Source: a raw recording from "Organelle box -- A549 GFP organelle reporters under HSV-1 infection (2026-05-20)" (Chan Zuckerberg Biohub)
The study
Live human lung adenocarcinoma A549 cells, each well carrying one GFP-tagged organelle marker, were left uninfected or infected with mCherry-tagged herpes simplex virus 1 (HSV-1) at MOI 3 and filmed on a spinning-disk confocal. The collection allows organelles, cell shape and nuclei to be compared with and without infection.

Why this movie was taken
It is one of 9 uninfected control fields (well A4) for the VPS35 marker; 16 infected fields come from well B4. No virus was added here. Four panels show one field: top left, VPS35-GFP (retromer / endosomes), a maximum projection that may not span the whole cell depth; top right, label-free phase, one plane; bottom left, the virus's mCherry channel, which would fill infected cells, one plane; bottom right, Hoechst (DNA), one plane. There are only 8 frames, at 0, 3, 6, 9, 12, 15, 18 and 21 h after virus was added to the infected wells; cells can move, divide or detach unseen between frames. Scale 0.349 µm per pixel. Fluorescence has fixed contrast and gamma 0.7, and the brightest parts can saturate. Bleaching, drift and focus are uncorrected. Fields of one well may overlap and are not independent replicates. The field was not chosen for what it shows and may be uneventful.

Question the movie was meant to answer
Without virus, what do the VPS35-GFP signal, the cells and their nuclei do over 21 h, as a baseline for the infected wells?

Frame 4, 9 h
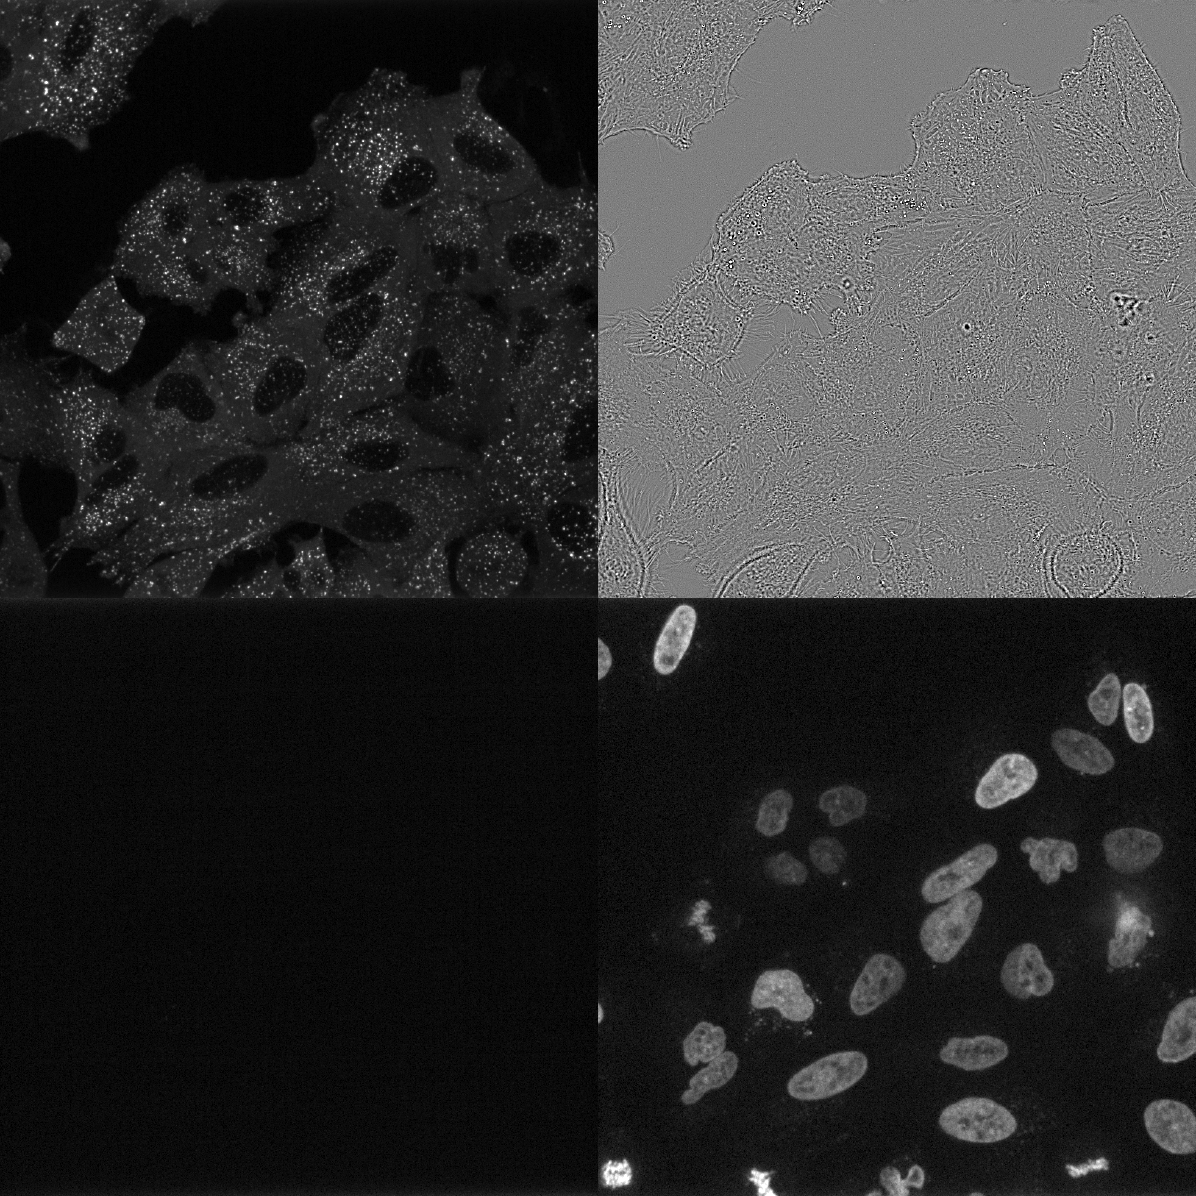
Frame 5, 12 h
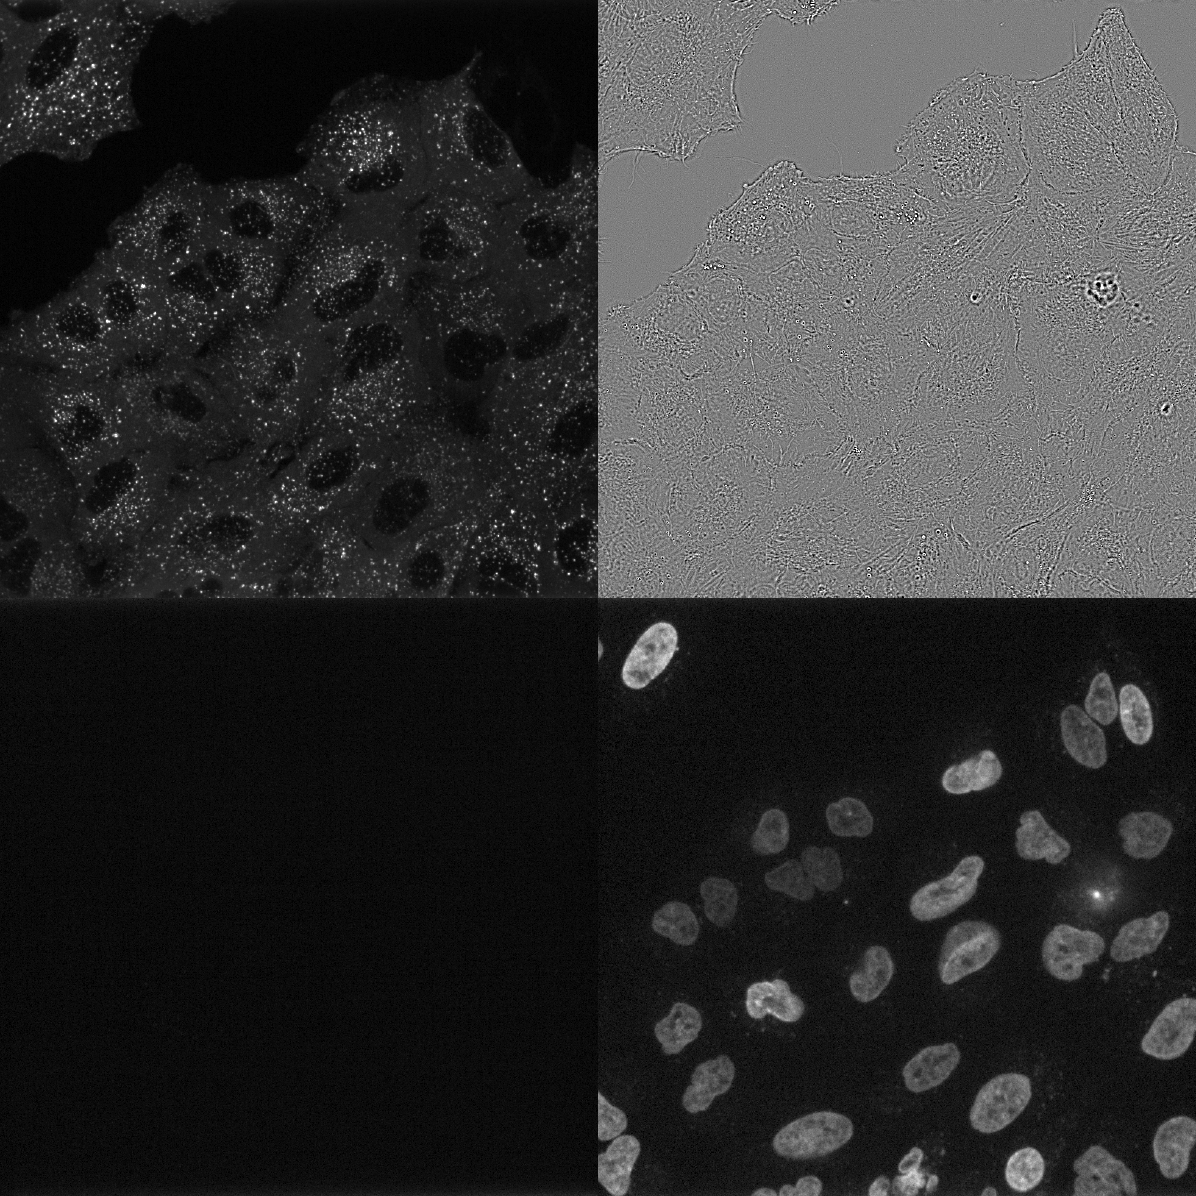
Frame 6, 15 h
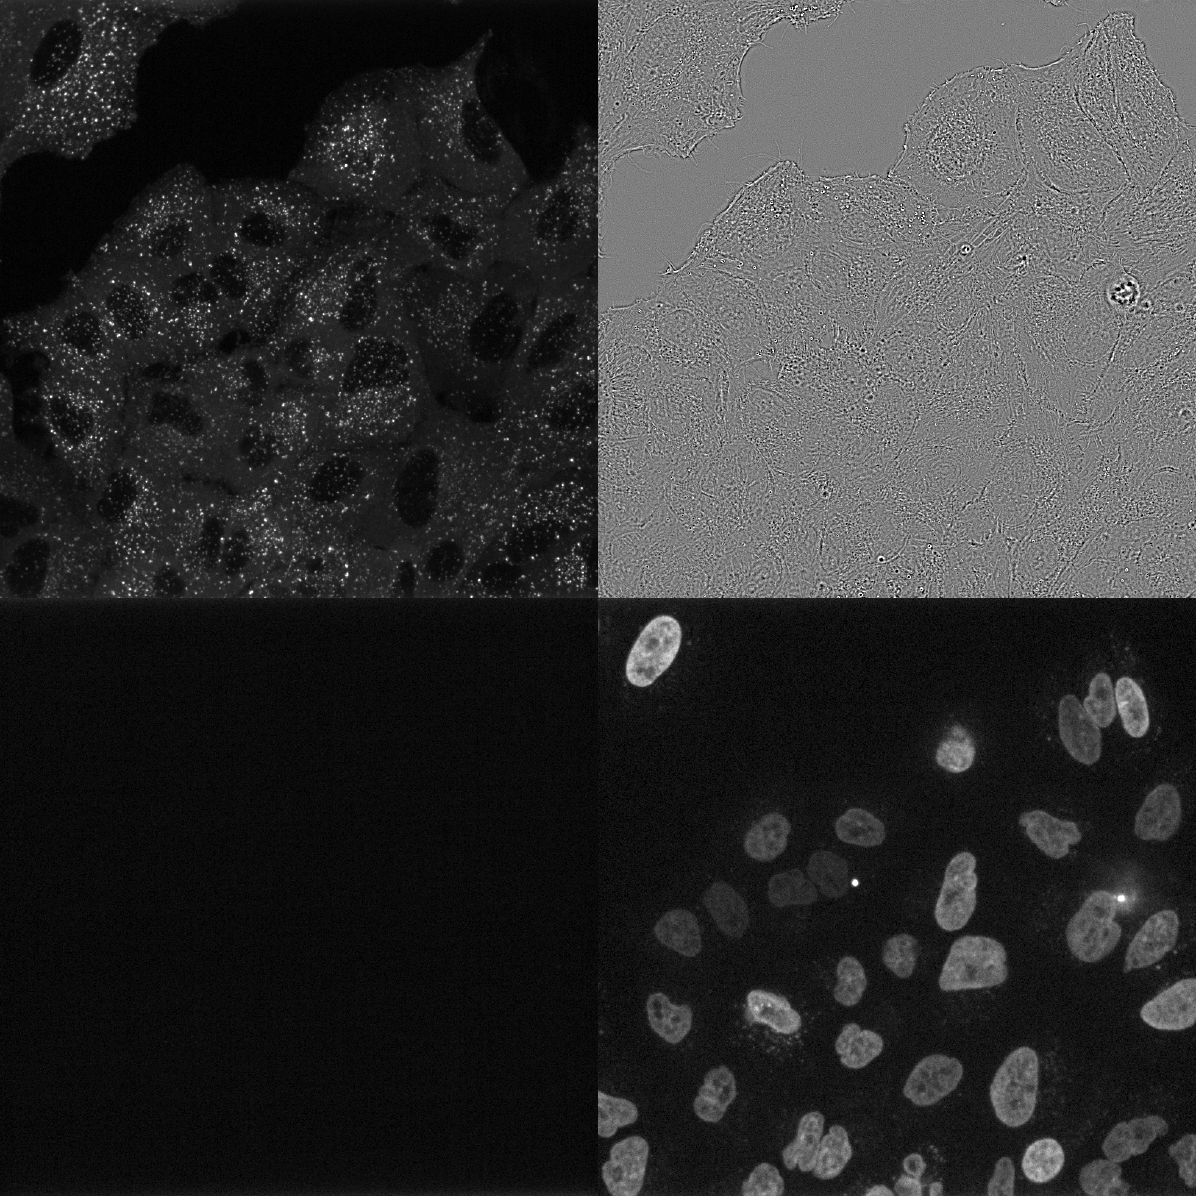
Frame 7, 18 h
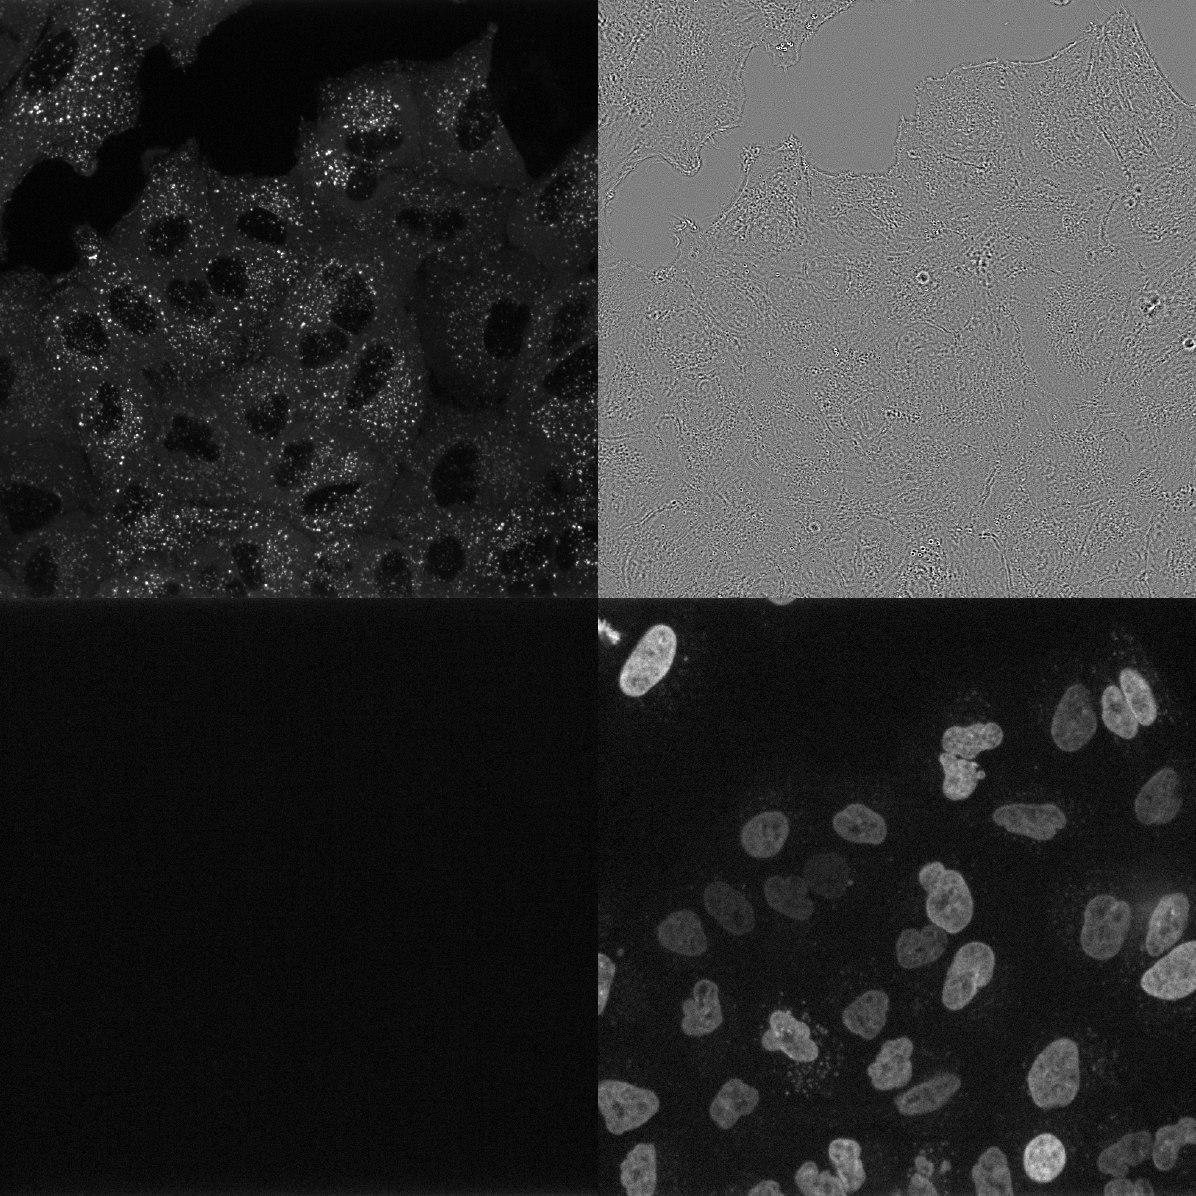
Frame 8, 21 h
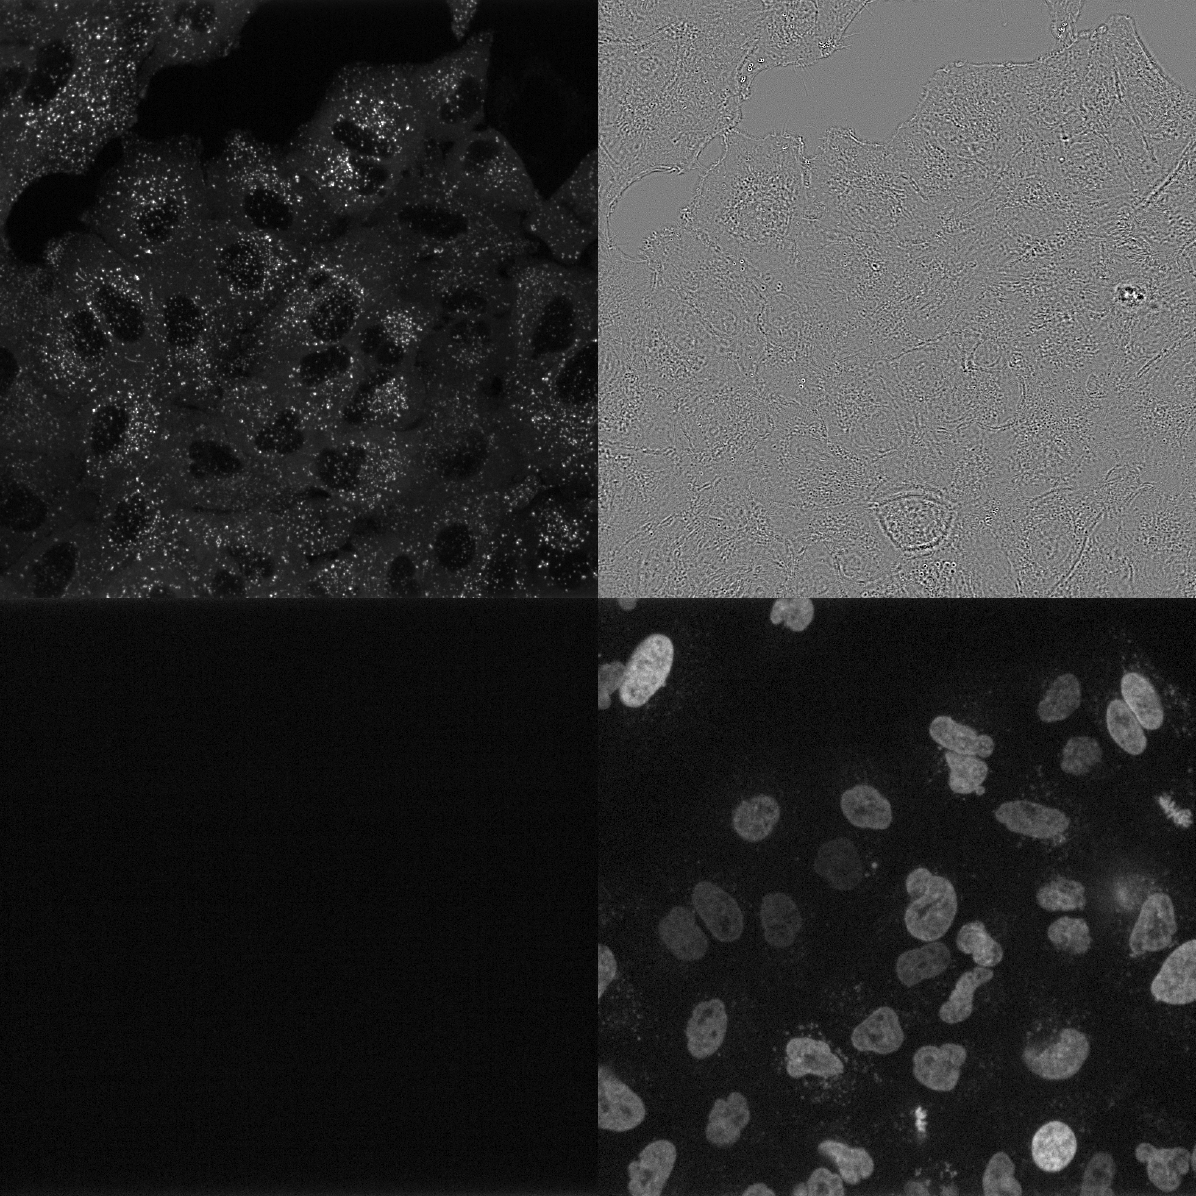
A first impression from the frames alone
Fine Hoechst-positive puncta build up in the cytoplasm of some cells late in the movie. The frames show clouds of small, weak spots outside the nuclei in the Hoechst channel. They are clearest at 15-21 h around one lobed nucleus and at 18-21 h around the uppermost pair, and are sparse or absent in most neighbours and at early times. The notes do not describe them. Hoechst is a weak base that can collect in acidic organelles, so lysosomal dye trapping is one reading. Mitochondrial nucleoids, cytosolic chromatin fragments, autofluorescent granules, mycoplasma, and spill-over of bright VPS35-GFP puncta are others. The uneven distribution between cells makes a uniform background less likely. If cytosolic DNA or dye-loaded lysosomes appear without virus, they matter as a baseline for DNA-virus wells.

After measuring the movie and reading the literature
DNA-dye specks around nuclei in uninfected cells
Faint specks in the DNA-dye channel surround the nuclei of many uninfected A549 cells; they are real, but some cells already have them at the start, and how much of the late increase is biology rather than a change of focus is not settled.

The tests that would identify these specks cannot be run here: no lysosome, mitochondrial or anti-DNA label, no unstained cells, no mycoplasma test and no Hoechst stack. What follows is a sighting and a set of counts, with the cause left open.

Many uninfected A549 cells carry fine Hoechst-positive specks around the nucleus. The first reader saw these correctly. After noise subtraction, 28 of 33 nuclei in the main field have at least three at 21 h, against 9 of 25 at 0 h. Across the four control fields it is 110 of 143 against 37 of 91. The lobed cell goes from 11 spots to 62, although noise peaks around it also rise, from 9 to 27.

They are not a purely late event. Twelve of 91 control nuclei already have ten or more at 0 h, some of them dense clouds in A4_4 and A4_5. In A4_4 the density of stronger spots is the same at 0 and 21 h. In the main field their number first halves, from 71 to 34, then climbs to 186.

Whether the climb is biology is about even. Hoechst is one plane, and all four control fields jump together between 15 and 18 h, with phase texture clearly falling in three. When late frames were blurred to match early nuclear edges, a 15 h over 6 h rise survived in the main field only, and a 21 h over 0 h rise survived in none of four. That test over-corrects, because the blurred frames hold fewer specks than the real early ones. Focus alone could therefore have produced the trend, but not the specks themselves.

GFP spill-over is unlikely. One cell with almost no VPS35-GFP has 28 to 37 specks late, before noise subtraction, and in the main movie only 13-16% of specks meet GFP at 18-21 h, against 7-8% by chance. Against this, two frames show a weak correlation with GFP, and GFP-poor nuclei had three or more specks in only 3 of 8 nucleus-frames. Autofluorescence is not excluded: a weak red excess exists, largest in bright early GFP-positive specks, but it does not grow with brightness in GFP-low ones.

The likeliest reading is dye, or dye-bound debris DNA, in lysosome-like vesicles (55-60%, inferred). The nearest paper opened, PMC6413746, shows extranuclear DNA with LAMP1 in old fibroblasts. The record has no paper and does not mention the specks. What is left is a baseline caution: in this dataset, Hoechst specks outside nuclei are not by themselves a sign of virus. The archive's LAMP1 wells would be the natural test.

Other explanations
- Late rise wholly from focus or imaged plane, about 45%. For: the blur matches above; a 15-18 h jump in 4 of 4 control fields (T3 319 to 561, 416 to 470, 238 to 393, 251 to 445), with phase texture falling clearly in 3 (10.8 to 9.0, 11.9 to 9.7, 12.1 to 9.5) and slightly in A4_4 (12.1 to 11.3), which has the smallest jump. Against: main-movie edges are flat from 6 to 15 h; nuclear internal texture falls at 18 h in all four fields.
- Autofluorescent granules, about 15%. For: weak mCherry excess at specks; among the brightest GFP-positive specks at 0-6 h it is 0.49±0.15 (n=65). Weak green signal at specks of the GFP-poor cell (0.36 against -0.05±0.07 at 18 h, 0.25 against -0.03±0.06 at 21 h). Against: among GFP-low specks mCherry does not grow with Hoechst brightness (ratio 0.010-0.024 for faint, 0.001-0.005 for brightest). Blue-only autofluorescence is not excluded.
- Cytosolic chromatin outside lysosomes, about 10%. Lobed nuclei and debris are present; no DNA test.
- Mitochondrial nucleoids, about 8%. Size fits the faint clouds; unequal load fits less well.
- VPS35-GFP spill-over, about 4%. Against: one GFP-poor cell with many specks, weak coincidence, no correlation in the main movie (-0.04 to 0.03). For: A4_8 at 0 h, rho 0.45, p 0.03 with GFP puncta and with cytoplasmic GFP; A4_4 at 21 h, rho 0.33, p 0.04 with cytoplasmic GFP (16 tests each, uncorrected). GFP-poor nuclei in control frames reached 3 specks in only 3 of 8 nucleus-frames and 10 in 1 of 8.
- Mycoplasma, about 3%. Perinuclear and cell-restricted; only PCR settles it.
- Noise or display scaling, under 2%.

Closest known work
Opened papers were read as passages around search words, not in full.
- Nearest: PMC6413746 (opened). Extranuclear DNA in old fibroblasts co-localises with LC3 and LAMP1 and is degraded by lysosomal DNASE2A. Same: DNA-type signal outside nuclei of uninfected cells. Differs: stained fixed old cells with markers; here unmarked live A549.
- PMC6143240 (opened): says DNA dyes, DAPI among them, have been used to image nucleoids in live cells, with stray nuclear light a drawback. Differs: SYBR Gold, checked against TFAM.
- PMC6952905 (opened): DAPI or Hoechst spots as a mycoplasma test; A549 inoculated on purpose and fixed.
- PMC4246133 (opened): strong acid or UV gives a green-emitting form of Hoechst 33258, with green detectable only at about pH 3 or below.
- PMC11468280 (opened): long-term Hoechst imaging; the passage returned does not discuss specks.
- PMC6385482 and PMC3187808 (opened): no passage on lysosomal Hoechst returned.
- PMC6756094 (abstract only): fluorescent palbociclib collects in acidic vesicles; another compound.
Left as new: only the counts in this dataset. I found no open paper showing Hoechst specks in live A549 over time, but ten searches of titles and abstracts cannot show there is none.

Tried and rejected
- GFP spill-over as main cause: unlikely, but the cleanest evidence is one GFP-poor cell.
- Nuclear Hoechst brightness as predictor: rho -0.11 to 0.50 over 16 frames, inconsistent.
- Broad autofluorescence: weak mCherry excess, not scaling with brightness in GFP-low specks; not fully excluded.
- Focus matching by blur: supports a rise in 1 of 4 fields for 15 h versus 6 h and in 0 of 4 for 21 h versus 0 h; over-corrects at large blurs.
- Infected well as time control: cell loss and changed nuclei make it unusable.
- GFP sharpness as a focus measure: cannot report the Hoechst plane because GFP is a projection.
- Phase panel: texture too dense to match granules by eye.

